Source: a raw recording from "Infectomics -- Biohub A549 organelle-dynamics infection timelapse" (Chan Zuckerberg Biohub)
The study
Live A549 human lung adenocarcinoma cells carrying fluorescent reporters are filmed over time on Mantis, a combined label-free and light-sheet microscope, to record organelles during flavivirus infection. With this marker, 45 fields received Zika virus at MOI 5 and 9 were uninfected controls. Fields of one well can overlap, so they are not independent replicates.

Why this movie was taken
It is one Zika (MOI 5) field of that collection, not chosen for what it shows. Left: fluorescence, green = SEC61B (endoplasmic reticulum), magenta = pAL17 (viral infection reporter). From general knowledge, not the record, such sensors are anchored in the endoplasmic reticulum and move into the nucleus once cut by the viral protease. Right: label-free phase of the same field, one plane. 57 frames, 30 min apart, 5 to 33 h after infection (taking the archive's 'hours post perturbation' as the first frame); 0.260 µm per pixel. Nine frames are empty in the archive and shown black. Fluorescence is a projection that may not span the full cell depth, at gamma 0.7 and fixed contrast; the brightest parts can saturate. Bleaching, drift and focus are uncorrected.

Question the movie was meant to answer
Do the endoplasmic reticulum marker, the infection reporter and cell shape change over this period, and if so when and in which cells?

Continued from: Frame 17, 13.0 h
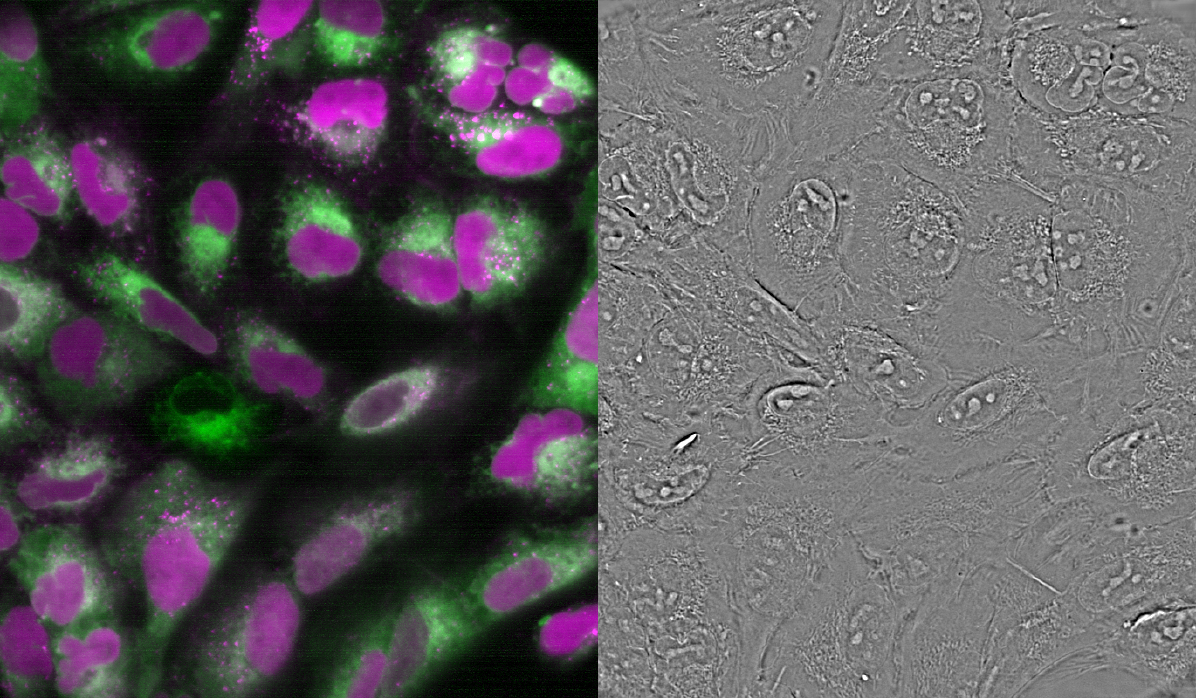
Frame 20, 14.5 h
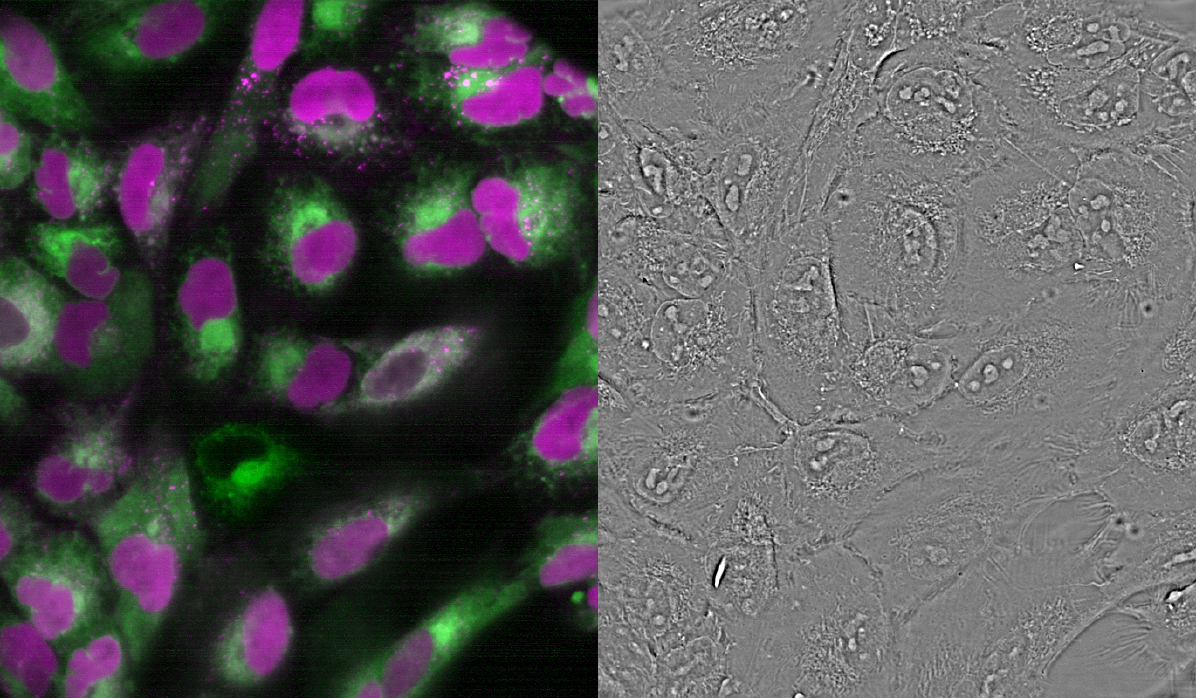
Dense ER is condensing into compact bodies beside the nucleus in several cells, following the reporter shift by some hours. In the small cell left of the ER-cap cell, the polar ER contracts stepwise into a smooth, rounded mass by 14.5 h. The SEC61B-rich cell also concentrates ER into a bright juxtanuclear clump from 13.5 h as it migrates. In other work, Zika replication membranes gather this way around the centrosome (PMC13517270); SEC61B overexpression could contribute in the latter cell.

Nuclear pAL17 now stands at roughly twice the ER level or more in most tracked cells, including the ER-cap cell, the small cell and the central cell that has moved up against its pale neighbour; this reflects emptying of the ER pool as well as nuclear filling. The pale cell is the exception, with about twice as much reporter over its ER as in its nucleus, arguing against extensive cleavage there.

The right-hand cell of the touching pair now has a constricted, dumbbell-like nucleus. The left-side spindle cell has retracted its tail, while the abnormal daughters have separated again. No new mitosis is evident.

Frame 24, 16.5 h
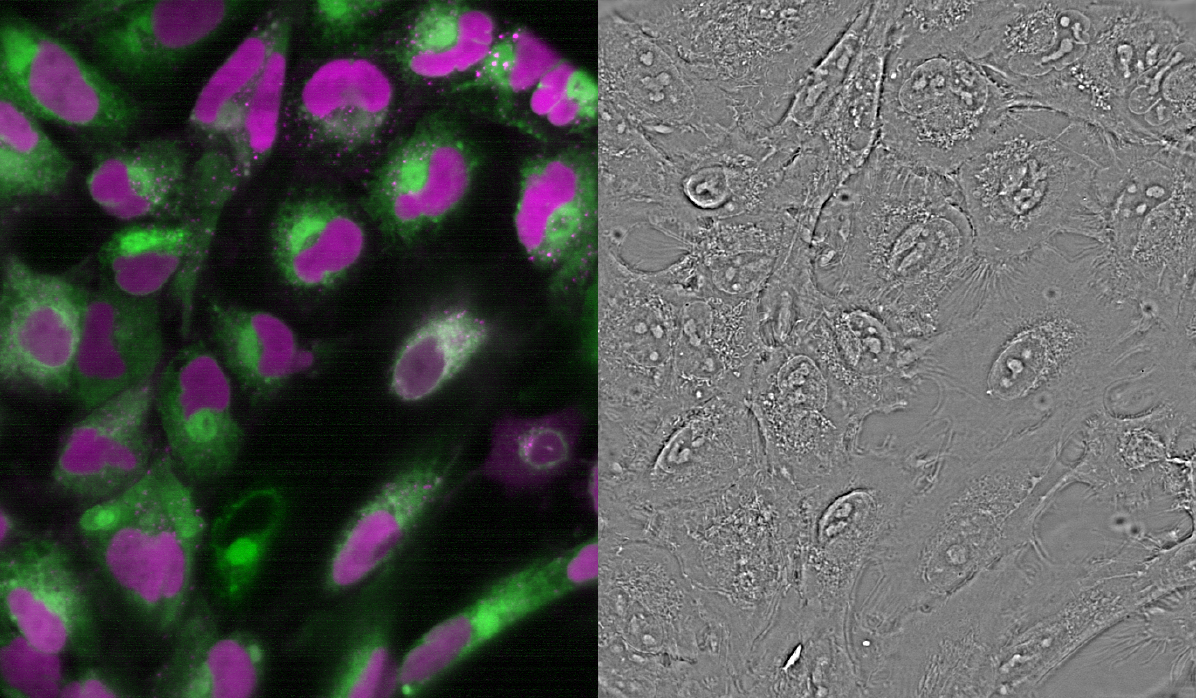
The dense ER beside several nuclei is reorganising into ring-like bodies that press into the nucleus, strengthening the case for viral remodelling. In the small cell left of the ER-cap cell, the smooth ER mass develops a darker core by 15.5 h and keeps it. The right cell of the formerly touching pair gains a similar ring in its nuclear notch, while the ER-cap cell's nucleus becomes more indented. Zika replication compartments in other human cells are ring-shaped, with the centrosome in the core (PMC13517270), which fits, though no centrosome is marked here. The pAL17 ratio stays high, at 2.5-fold or more in the ER-cap and small cells; the pale cell still holds its reporter over the ER.

The right-edge pAL17-rich cell most likely divides. At 15.5 h its reporter fills the cell and its nucleus and nucleoli vanish in phase; by 16 h a small rounded body on retraction fibres abuts another at the field edge, and by 16.5 h it respreads around one small SEC61B-rimmed nucleus, still tied to the edge by a thin bridge. The other daughter lies mostly out of view. The SEC61B-rich cell condenses its ER into a compact globule, still without nuclear pAL17.

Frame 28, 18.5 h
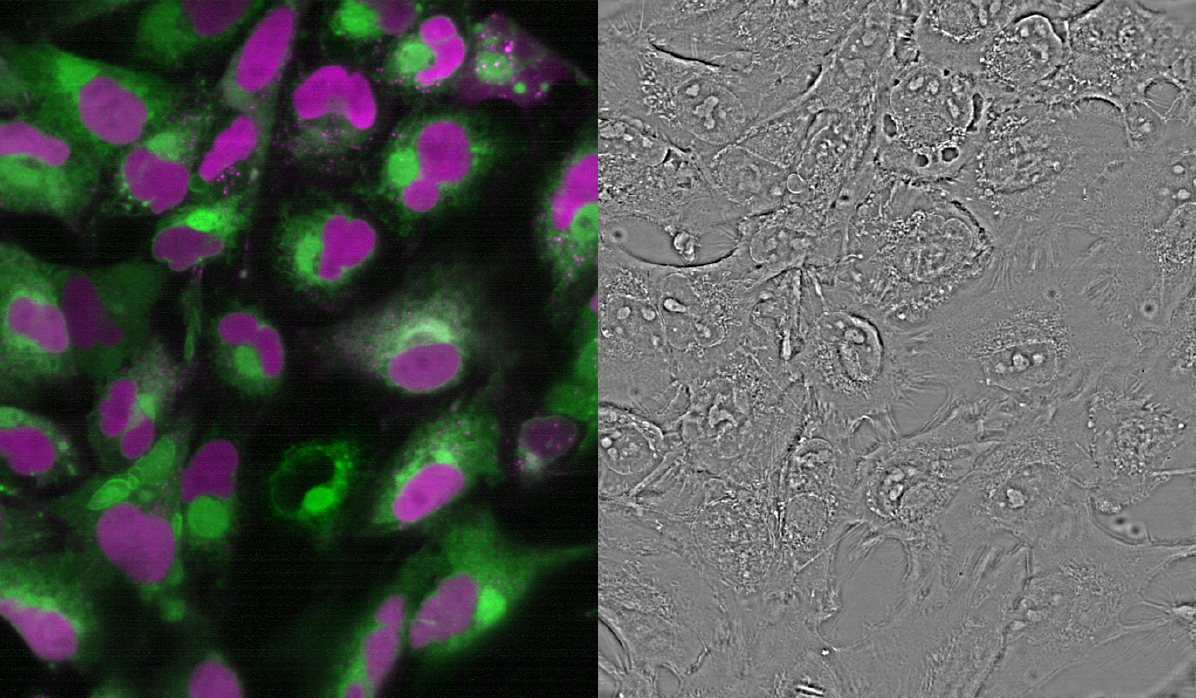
Perinuclear ER is condensing in more cells, and the pale central cell, the last tracked cell to do so, now moves its reporter into the nucleus. At 16.5 h its nucleus held about half the ER's pAL17; it draws level near 18 h and is about 1.3 times brighter at 18.5 h, while the cell has spread, making thickening a weak explanation. This is some seven hours after its neighbours, as expected if this cell was infected, or built up protease, later. The elongated cell below it gains nuclear pAL17 further as dense ER appears beside the nucleus from 17.5 h.

In the small cell, the ER body loses its dark core by 18 h and becomes a larger, uniform globule, so the ring was transient. The ER-cap cell's nucleus curves around its ER mass, then folds into two lobes, consistent with mechanical deformation.

The small right-edge daughter regains nuclear pAL17 as its cytoplasm clears by 17.5 h, as expected on mitotic exit. At the upper right, the puncta-rich cell has lost nuclear confinement by 18.5 h around an intact ER globule. The SEC61B-rich cell keeps its globule and pAL17-free nucleus.

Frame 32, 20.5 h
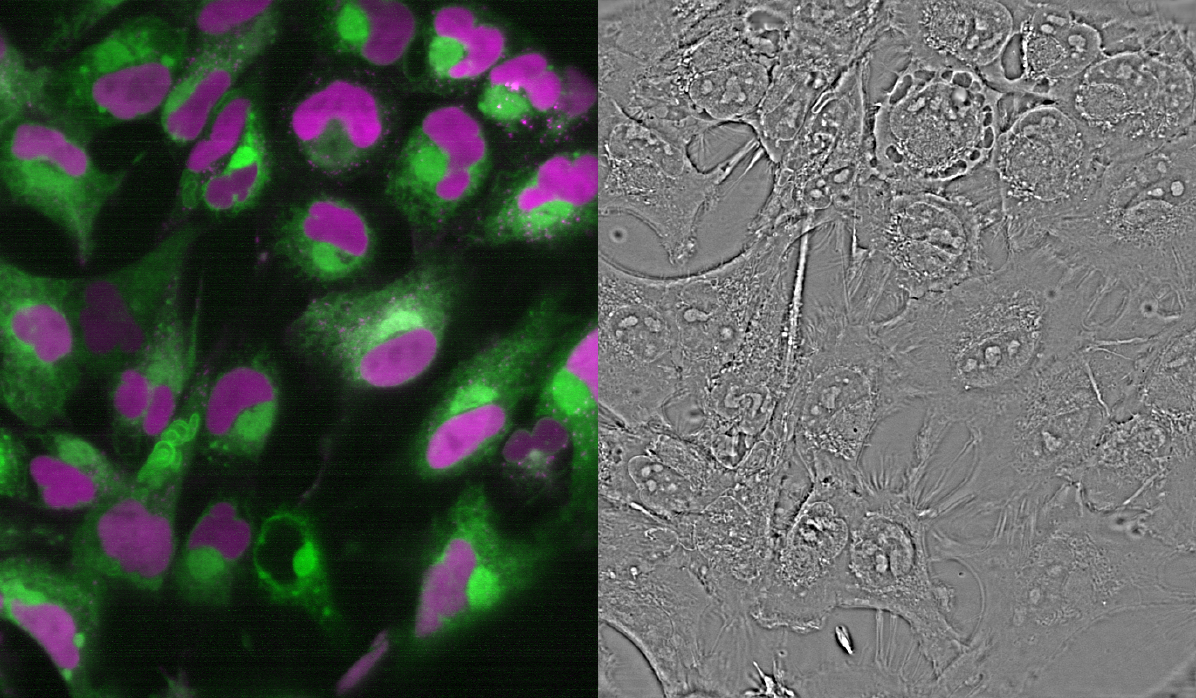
Perinuclear ER is compacting further, and the pale central cell now follows its reporter shift with an ER change. Its loose ER arc gradually closes into a dense cap against the nucleus by 20.5 h, while its nucleus-to-ER pAL17 ratio edges from 1.3 to 1.5. The elongated cell below it does the same, patchy ER merging into one mass beside a bright nucleus. The order, protease first and membrane packing after, repeats what other cells did earlier.

The puncta-rich cell at the upper right divides. Its diffuse reporter resolves into two bodies at 19 h and two small nuclei at 19.5 h, and by 20 h both cells have refilled nuclei. The ER globule and brightest puncta stay with one daughter. So a cell with nuclear reporter and a globule can still divide.

The bilobed nucleus left of the pale cell becomes kidney-shaped around its ER mass by 19.5 h, so that lobing was reversible.

One cell at the lower edge is probably dying: its surface becomes granular and blebbed at 19 h, it shrinks to a faintly labelled remnant at 19.5 h and is gone by 20 h, most likely detached. The SEC61B-rich cell, still free of nuclear pAL17, keeps its globule and extends a process.

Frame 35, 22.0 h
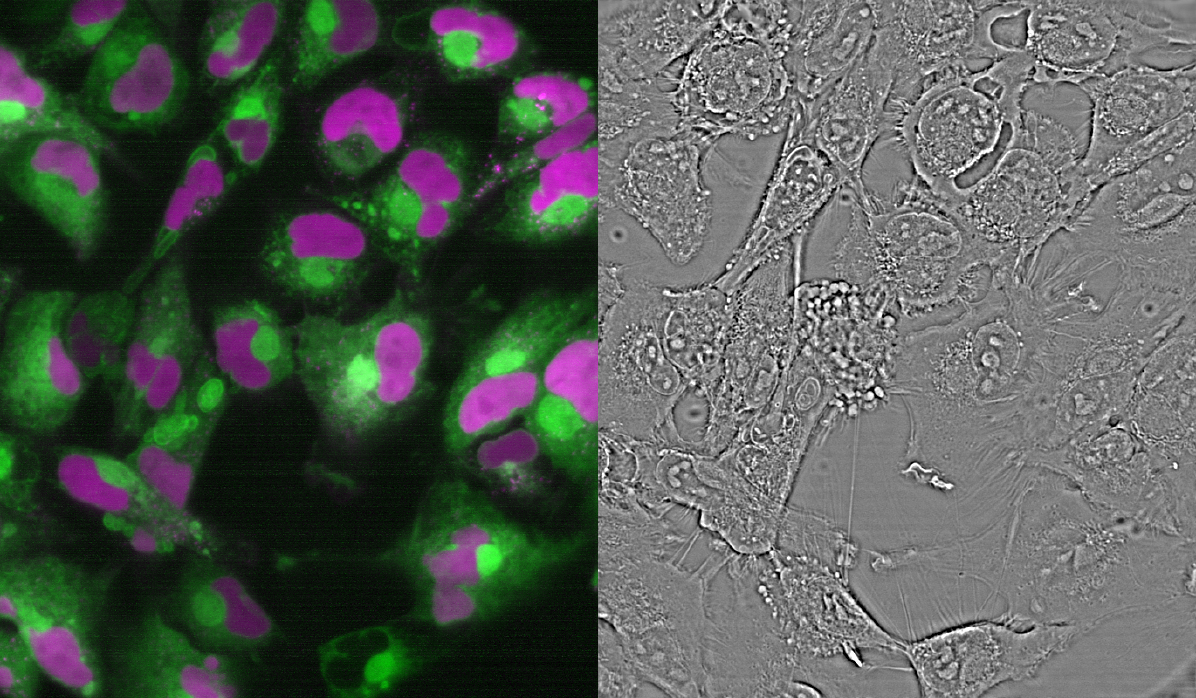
Perinuclear ER is condensing into smooth, sharply bounded globules, and one cell carrying such a body now shows severe damage. In the pale central cell, the ER cap rounds up by 22 h as its oval nucleus bends around it, while nuclear pAL17 stays high without clearly rising further. The elongated cell's ER mass similarly tightens into an oval body. Viral replication membranes remain the likeliest common explanation, with the bodies probably helping to deform the nuclei.

Just left of the pale cell, a cell with an ER globule in its kidney-shaped nucleus contracts by 21.5 h, then becomes covered in large blebs by 22 h. Its nucleus still holds pAL17 and is not fragmented, so this may be early death, although blebbing can be reversible.

The cell with the two-lobed nucleus in the upper right gains peripheral SEC61B-positive droplets from 21 h, suggesting ER swelling or fragmentation. The SEC61B-rich cell keeps its globule and pAL17-free nucleus.

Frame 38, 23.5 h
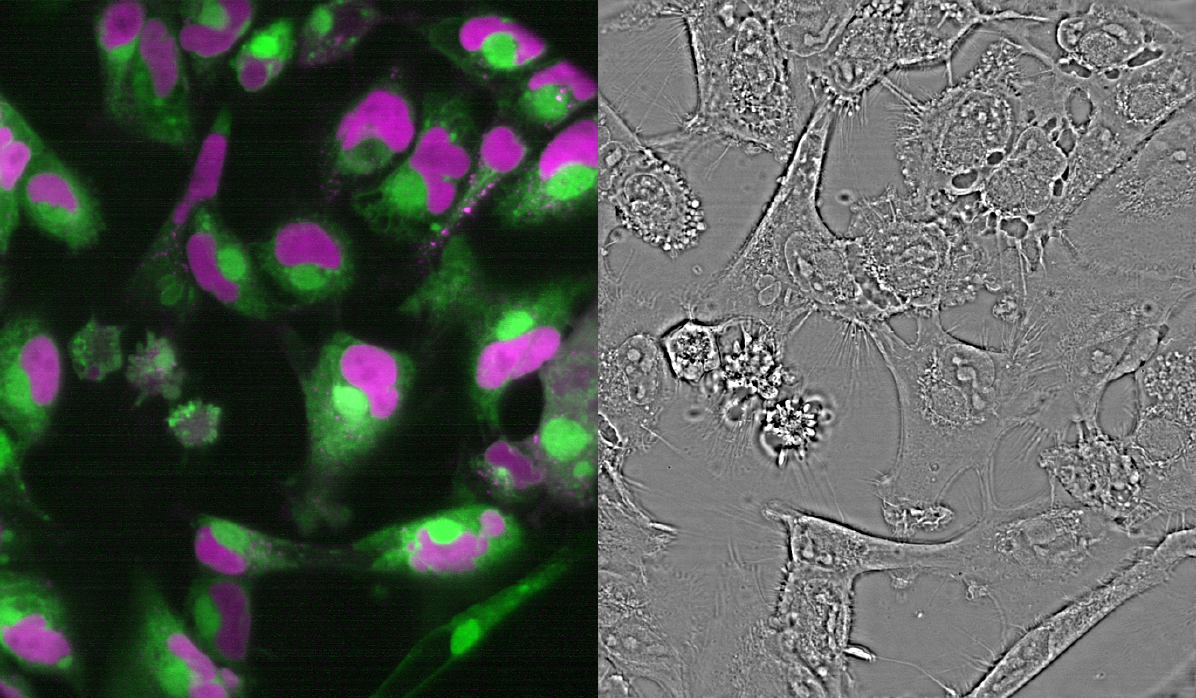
Cell death has now reached a cluster of neighbours left of centre. The faint cell beside the left-edge cell shrinks into a blebbed body by 22.5 h. By 23 h two more have followed, including the one with ring-like ER bodies, and by 23.5 h all three are spiky remnants. Their confined nuclear pAL17 is lost as SEC61B breaks into peripheral droplets, so envelope and probably plasma-membrane integrity failed within about half an hour. Zika cytotoxicity is the likely cause: uninfected fields imaged the same way keep filling with intact cells at this time, which argues against light stress.

The kidney-nucleus cell I suggested might be dying instead lost its blebs by 22.5 h and migrated upward, still carrying its ER globule; its blebbing was reversible.

In the pale central cell, the nucleus pinches into unequal lobes around its globule while pAL17 edges brighter, though the cell also contracts. The cell below it develops a ragged, budding nucleus. Two globule-bearing cells lose nuclear confinement, one at the top edge at 22.5 h and one at the right edge at 23.5 h, where nucleoli also vanish, so mitosis is likely there. The SEC61B-rich cell stretches into a spindle, its nucleus still without clear pAL17.

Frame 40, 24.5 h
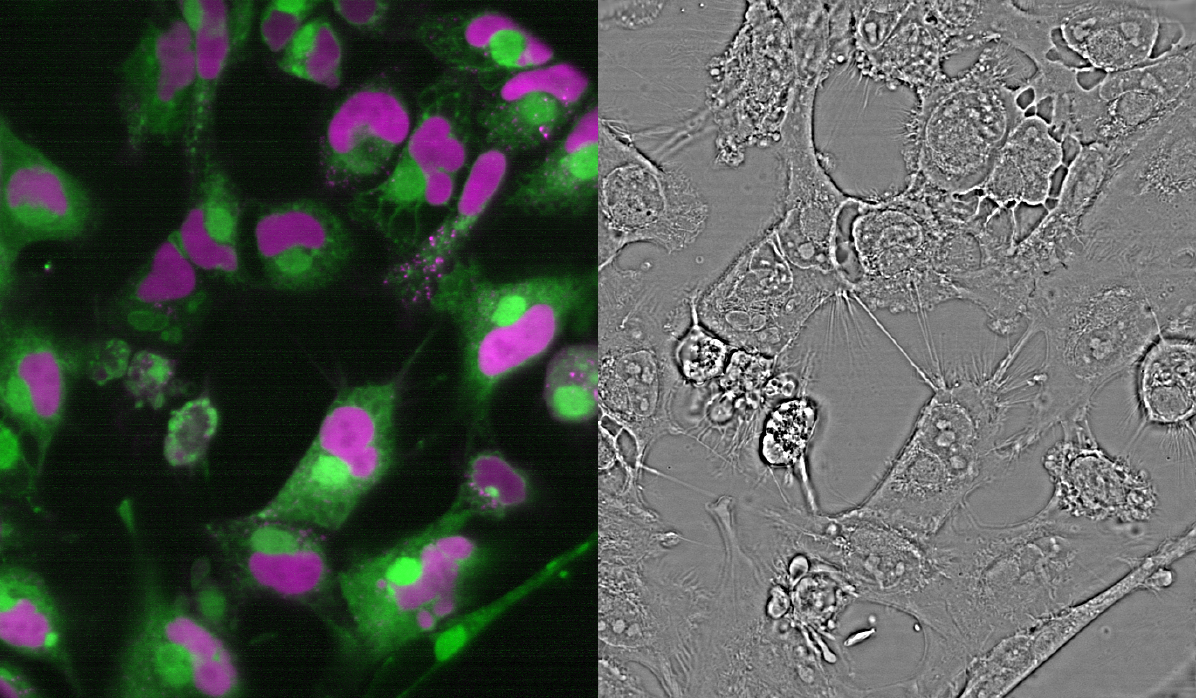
Cell death now takes a cell with an ER globule: the small cell first seen left of the ER-cap cell, which had drifted to the lower edge. At 23.5 h it still confined pAL17 in a nucleus curved around its globule. By 24 h it is rounded and blebbed, with the globule still visible but little nuclear signal, and by 24.5 h only faint SEC61B droplets and long blebs remain. Loss of nuclear and plasma-membrane integrity is again the likely reading. Other globule-bearing neighbours survive.

The right-edge cell has rounded up on retraction fibres, its reporter still diffuse around an intact ER globule. At 24 h a reporter-poor patch lies beside the globule, perhaps chromosomes, so mitosis fits better than simple envelope rupture, though no clear bar or daughters are visible yet.

In the cell with the ragged nucleus, the ER mass tightens into a round globule as the nucleus splits into more lobes and small bodies. These retain pAL17, so their envelopes are probably mostly sealed. The cell to the pale cell's upper right instead smooths its creased nucleus while keeping its globule, so a globule does not dictate lobing. The pale cell's nuclear pAL17 stays high without rising further.

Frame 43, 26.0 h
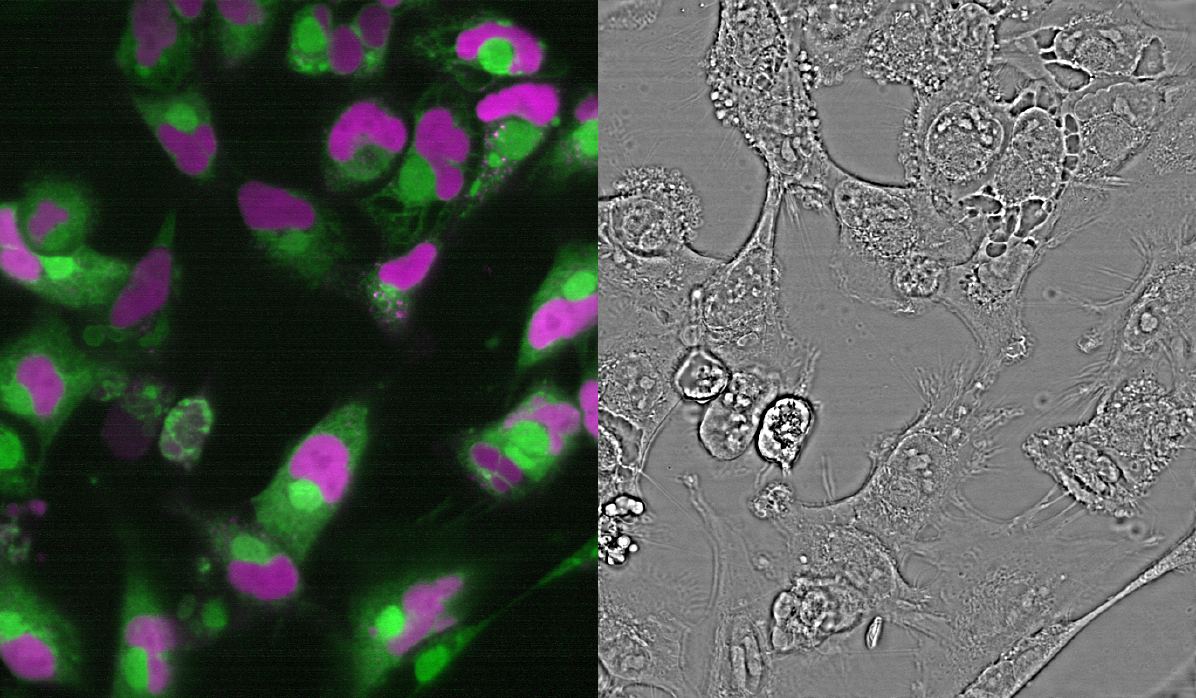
The right-edge cell recovers nuclear confinement without losing its ER globule, so its diffuse reporter at 24.5 h was not the start of immediate death. By 25 h it respreads with pAL17 still in the cytoplasm and only a faint nucleus; over the next hour the cytoplasm clears as a lobed nucleus fills around the globule. A second pAL17-positive nucleus emerges at the field edge as this happens. With the earlier rounding and loss of nucleoli, mitotic exit with a sister at the edge is the best reading, although separation itself is not seen and envelope repair cannot be excluded. This refilling is not evidence of new cleavage.

The small cell beside it divides its single nucleus into several SEC61B-rimmed, pAL17-filled compartments by 25 h. It shows no diffuse-reporter stage in these frames, favouring interphase lobing or fragmentation over mitosis.

Among the dead cells left of centre, a smooth swollen body with faint pAL17 and little SEC61B appears from 25 h, probably a ballooning membrane bleb. Another blebbed, fragmented cell is present at the left edge by 25.5 h. The pale cell keeps its globule and steady nuclear pAL17.

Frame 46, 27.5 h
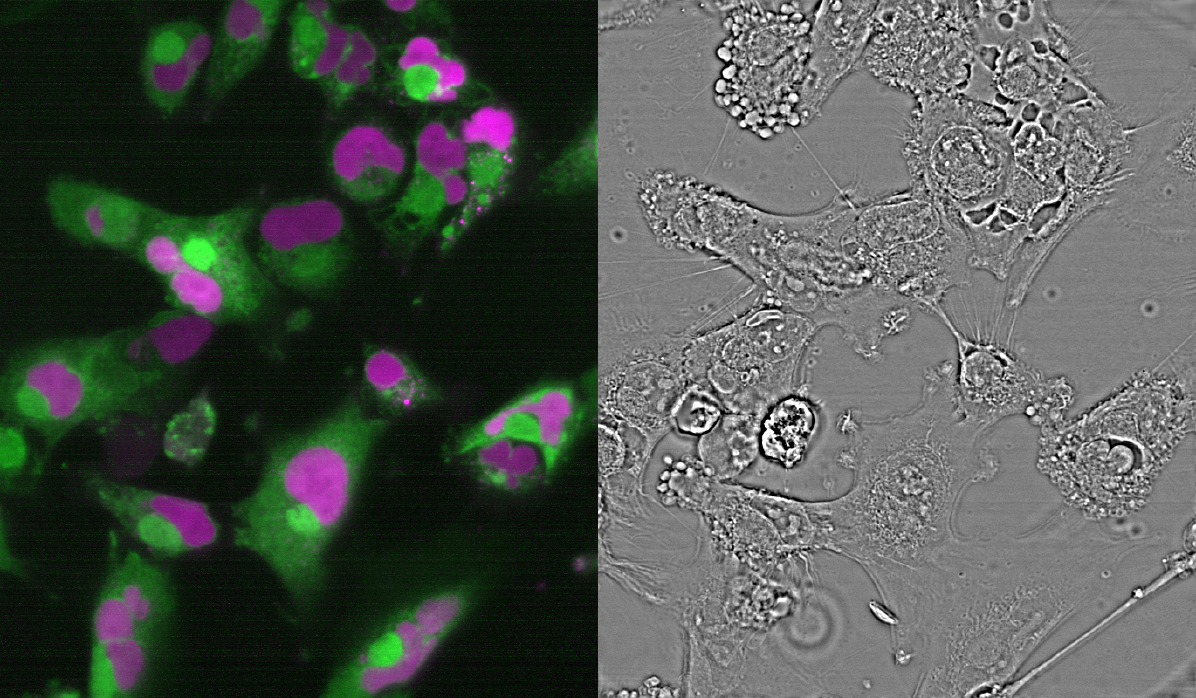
Nuclear lobing is progressing in cells that carry ER globules, while the reporter stays confined. In the left-hand cell with the bright globule, a double-lobed nucleus stretches over 27 h and by 27.5 h forms two rounded compartments joined, if at all, by a narrow bridge; the uppermost right-hand cell's arched nucleus likewise breaks into several lobes. Neither shows a diffuse-pAL17 stage, so interphase deformation by the globule and cytoskeleton is likelier than division.

Effects still vary between cells. Below centre, one nucleus bends into a crescent, then lies as a smoother bar beside its globule. The pale cell next to it, now broad, spreads as its globule becomes smaller and fainter, perhaps by loosening or moving out of focus, with steady nuclear pAL17.

The kidney-nucleus cell, which blebbed and recovered at 22-22.5 h, has reached the top left. It retracts its tail by 27 h and is again covered in large blebs, yet keeps its globule and nuclear reporter. That is repeated cortical stress, not yet envelope failure. The SEC61B-rich cell's nuclear region has left the field.

